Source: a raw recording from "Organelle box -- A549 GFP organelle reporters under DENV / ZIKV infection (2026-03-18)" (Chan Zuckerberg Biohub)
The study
Live human A549 lung adenocarcinoma cells, each well carrying one GFP-tagged organelle marker (MAP4, TOMM70, VPS35, ATG101, ATP1B3 or RAB11A), were imaged in 3D every 6 hours on a spinning-disk confocal, in two uninfected wells, a Dengue-virus-infected well and a Zika-virus-infected well.

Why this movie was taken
It is one of 8 Zika fields with this marker, in a collection that allows organelles and cell shape to be compared across conditions; it was not picked for what it shows. Left: GFP-tagged ATP1B3, a plasma membrane marker, as a maximum projection that may not span the cells' whole depth (gamma 0.7; brightest parts can saturate). Right: label-free phase reconstructed from brightfield, one plane. No channel reports which cells are infected, and the predicted nucleus and membrane channels are not shown. Scale 0.353 µm per pixel. There are only 4 frames, at 0, 6, 12 and 18 h after the first; filming began a few hours after virus was added, exact delay and dose not given. Cells can move, divide or detach unseen between frames. Contrast is fixed; bleaching, drift and focus are uncorrected. Fields of one well may overlap and are not independent replicates.

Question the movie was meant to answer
Do the ATP1B3 signal, cell shape or cell number change over 18 h in a Zika-infected well, and do any changes differ from those in uninfected or Dengue-infected wells?

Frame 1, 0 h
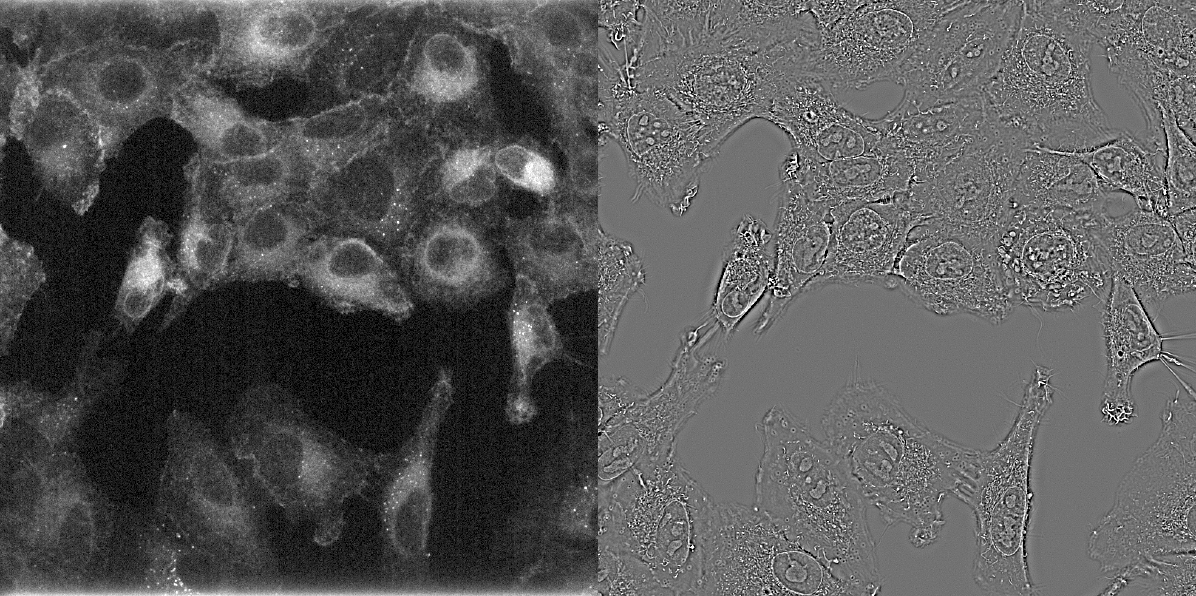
A549 cells, from human lung adenocarcinoma, grow here as a loose epithelial sheet with large cell-free gaps. Each carries GFP on ATP1B3, a β subunit of the Na⁺/K⁺-ATPase. In other work, β subunits join the catalytic α subunit in the ER, help it fold, and escort it through the Golgi to the plasma membrane, where the pump exports three Na⁺ and imports two K⁺ per ATP, maintaining ion gradients and cell volume. Zika replicates on ER membranes and buds into the ER, so infection could plausibly disturb the pump's synthesis, its delivery or the cell's shape.

The cells are mostly well spread and attached, with intact nuclei and nucleoli in phase. ATP1B3 marks some cell-cell borders and ruffled free edges, but much signal lies around dark nuclei, and a rim outlines the nucleus in the narrow bright cell in the gap. That pool is probably ER and Golgi, with the scattered puncta probably endosomes or transport carriers; the projection also adds surface membrane above and below. Brightness varies widely, perhaps through expression or cell thickness. One cell at the sheet's lower edge has coarse, vacuole-like texture around its nucleus and a bright perinuclear ring. This could be early stress, but nothing identifies it as infected, and this frame is no uninfected baseline.

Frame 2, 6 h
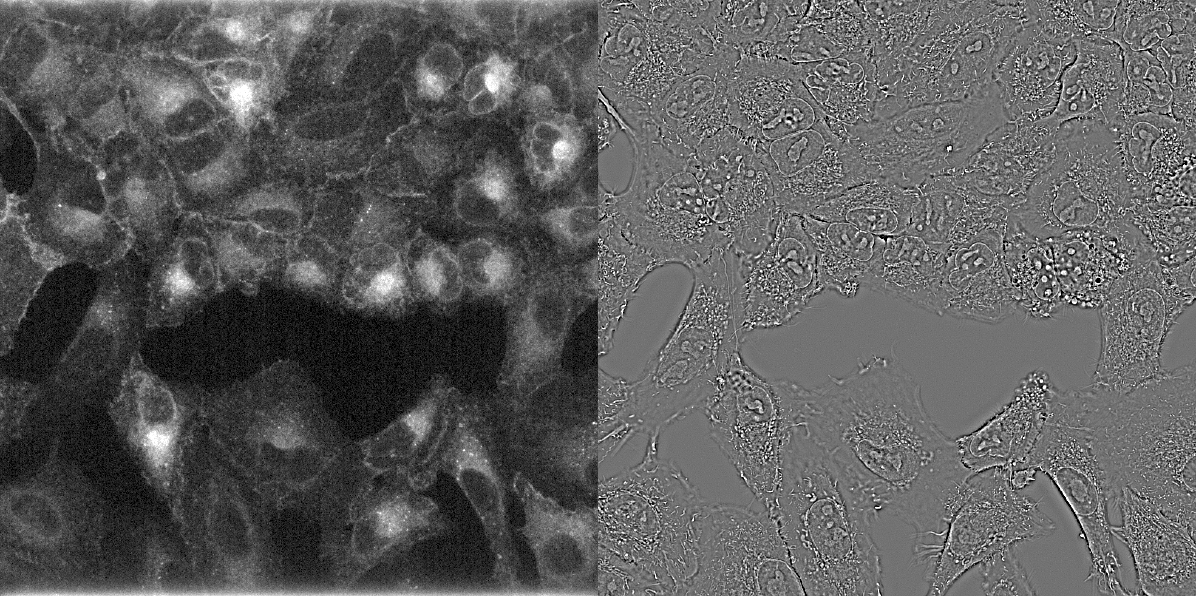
The main change is inside the cells: many now gather ATP1B3 into a compact, bright mass on one side of the nucleus, where at 0 h most had a diffuse haze or ring and only a few had such a mass. In several, such as those along the sheet's lower edge, the mass sits against the nucleus, which looks pushed aside, indented or lobed. In other work, Zika replication membranes and ER gather on one side of the nucleus in A549 cells (about 80% of infected cells by 24 h after infection, PMC13288479), so pump subunits held in the ER could be collected there. Golgi retention, Golgi turned toward the free edge or local cell thickening could look similar, and uninfected wells also contain one-sided pools, so the mass alone does not mark infection. Junctional ATP1B3 persists, so surface protein has not been broadly lost.

Where one vacuolated cell stood at the sheet's lower edge, two adjoining cells with smaller nuclei now share the same coarse texture. They are probably its daughters, though the division was not filmed. Round vacuoles crowd their outer margins; other conspicuous round bodies lie within the nuclei and are nucleoli. Swollen ER is possible, since Zika can cause it, but endosomes, lysosomes or lipid droplets fit too, and vacuoles were already present at 0 h.

Meanwhile the cells have spread, closing the upper gaps and narrowing the central one; open space falls from about a quarter of the field to an eighth. More cells are present, with visible nuclei rising from roughly 30 to just over 40, through division or migration unseen between frames.

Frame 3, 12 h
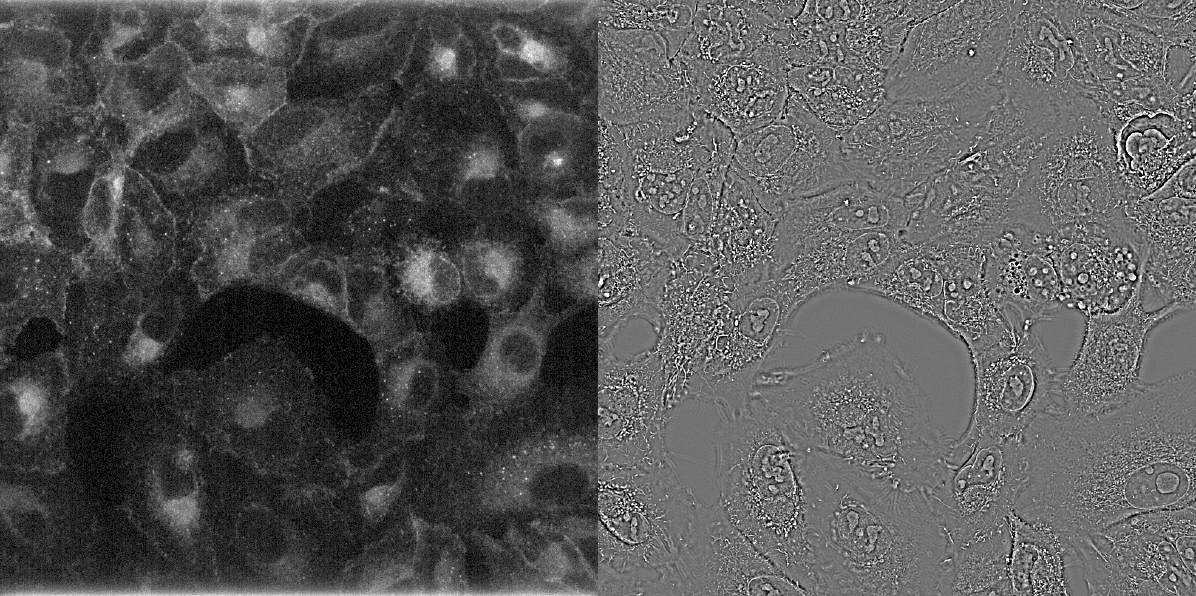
The sheet keeps moving into its largest gap, which is now a crescent between a smooth, concave sheet edge and the broad, flat cell that has spread out opposite. Cells occupy its former right side, probably through spreading and migration. Such arcs often form in epithelia under edge tension, but actin is not labelled here.

The bright juxtanuclear ATP1B3 masses do not build up further: many cells along the gap now have a fainter, more diffuse pool, and mean signal over the cells is about a quarter lower than at 6 h. This weakens the idea that the 6 h masses were progressive viral collection of ER. Flattening thins the cytoplasm and could lower projected signal, while reduced synthesis, bleaching, focus or onward delivery could also contribute. Fine borders persist, so the pump subunit still reaches or remains at the surface.

The vacuolated pair is an exception: both cells stay attached and keep strong one-sided masses, one of them ragged and studded with dark droplets, while round vacuoles roughly 2-3 µm wide line the other's outer margin. This is membrane or lipid stress without lysis, possibly infection, though unproven. Near the right edge, a cell has thick, curved phase boundaries enclosing a smooth crescent around an indented nucleus. ATP1B3 fills the crescent at about the level of the nearby cytoplasm, well above cell-free ground, so it is probably a compartment or fold of the cell from which granules are excluded, rather than a gap left by retraction. Widespread detachment is not apparent.

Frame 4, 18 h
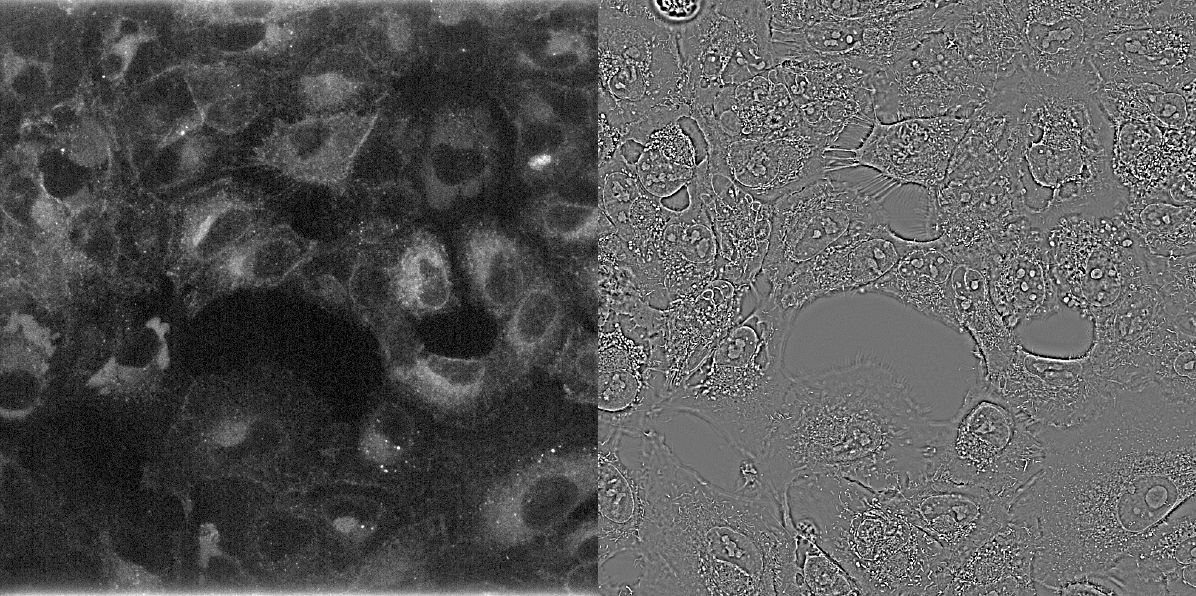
Several cells now pack ATP1B3 into smooth, sharply bounded domains beside the nucleus. Left of the main gap, a compact pool at 12 h has given way to lobed patches around the nucleus; a cell at the left edge, a round cell in the upper sheet and another near the upper right have similar ones. In phase, the clearest domains are outlined, smooth areas without granules, yet they hold several times more ATP1B3 signal than cell-free ground, so they are not gaps between cells. ATP1B3 fills them evenly and mitochondria and vesicles seem excluded, as expected if membrane is tightly stacked or folded. Convoluted or stacked ER is plausible: in other work Zika builds convoluted perinuclear ER (PMC10754076), but overexpressed ER membrane proteins can also stack ER (PMC2737311). Dilated ER and folded surface membrane remain possible. One cell above the gap instead has a dense perinuclear streak.

Adhesion is also being remodelled. An upper-central cell has pulled in, leaving straight retraction fibres tethered across newly exposed space, and a refractile round cell at the top edge could be mitotic or dying. Closure of the main gap has stalled: the arc-shaped sheet edge barely advances, and the flat cell opposite draws its front back by about 10 µm while the lower end of the crescent fills in, so the open area does not shrink.

The vacuolated pair stays attached with fewer vacuoles, mostly along one margin, and its ATP1B3 spreads more loosely around the nuclei. Overall signal is slightly lower again. Most cells stay attached, without obvious net loss.

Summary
ATP1B3 is a Na⁺/K⁺-ATPase β subunit. In other work, β subunits assemble with the α subunit in the ER, and only assembled pumps leave for the Golgi and plasma membrane (PMC8192048), where they maintain ion gradients and cell volume. Here, GFP-ATP1B3 marks borders and free edges in every frame, along with a large internal pool, probably ER, Golgi and carriers.

That pool was mostly diffuse or ring-shaped at 0 h, condensed into bright juxtanuclear masses in many cells by 6 h, and was weaker or more diffuse in many by 12 h. By 18 h, several cells held smooth, sharply bounded domains beside the nucleus, filled with ATP1B3 and free of granules in phase. The pool therefore reorganized without steadily accumulating.

One vacuolated cell at 0 h was replaced at the same place by a vacuolated pair at 6 h, probably its daughters; their vacuoles persisted at 12 h and were fewer by 18 h. Meanwhile the sheet became more crowded, largely by 6 h, and its gaps narrowed until 12 h through spreading, probably with migration and division. The main gap then stopped closing. Most cells stayed attached; one cell had left retraction fibres and another was round at 18 h.

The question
The movie answers this partly. ATP1B3 distribution changes: masses at 6 h, partial dispersal at 12 h, and bounded domains in several cells at 18 h. Mean signal over the cells falls by about a third from 0 to 18 h. Open space falls from about 26% to 6–7% of the field, nearly all by 12 h. Visible nuclei rise from roughly 30 to just over 40 by 6 h, with no obvious net loss afterwards; unseen movement and division prevent a true count of births or deaths.

A small comparison helps. A second field of the Zika well also dims by more than a quarter and shows similar smooth domains at 18 h. Three uninfected fields change by only about 10% or less over the same period, and no such domains were recognized in them at 18 h, nor in one Dengue field, which dims by about a quarter. Bleaching alone therefore explains the Zika dimming poorly if exposures matched, although the uninfected fields are sparser, and cell thickness and focus are uncontrolled. One-sided juxtanuclear pools and gap closure occur in the uninfected fields too, so they are not Zika-specific. With one Zika well, few fields and no infection marker, the domains and the dimming are candidate infection effects, not established ones.

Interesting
1. ATP1B3-filled, granule-free domains (18 h). They may be stacked or convoluted ER, formed through viral remodelling or tagged-protein overexpression, dilated ER, or folded surface membrane. I am confident they are parts of cells rather than gaps, and unsure of their identity. Co-stain calnexin and viral NS3 or double-stranded RNA, follow with correlative electron microscopy, and compare expression-matched uninfected cells.

2. Vacuolation without visible loss of the pair (0–18 h). In other work, Zika can cause ER-derived vacuoles that precede paraptosis-like death (PMC9555206), but macropinosomes, swollen lysosomes or lipid droplets also fit, and the vacuoles were present at the first frame. I am fairly confident vacuolation declined in this pair, and unsure of its origin. Image every few minutes with an ER marker, fluid-phase dextran, LAMP1 and a lipid dye, then stain for viral envelope protein.

3. Gap-facing masses (6 h). Several front-row cells hold their ATP1B3 mass on the side facing the gap, although the vacuolated pair and one elongated cell do not. This could be Golgi turned toward the free edge, as in other migrating cells (PMC3846482), rather than a viral effect. Confidence is low, from few cells. Measure GM130 and centrosome angles in edge and interior cells, with and without virus.

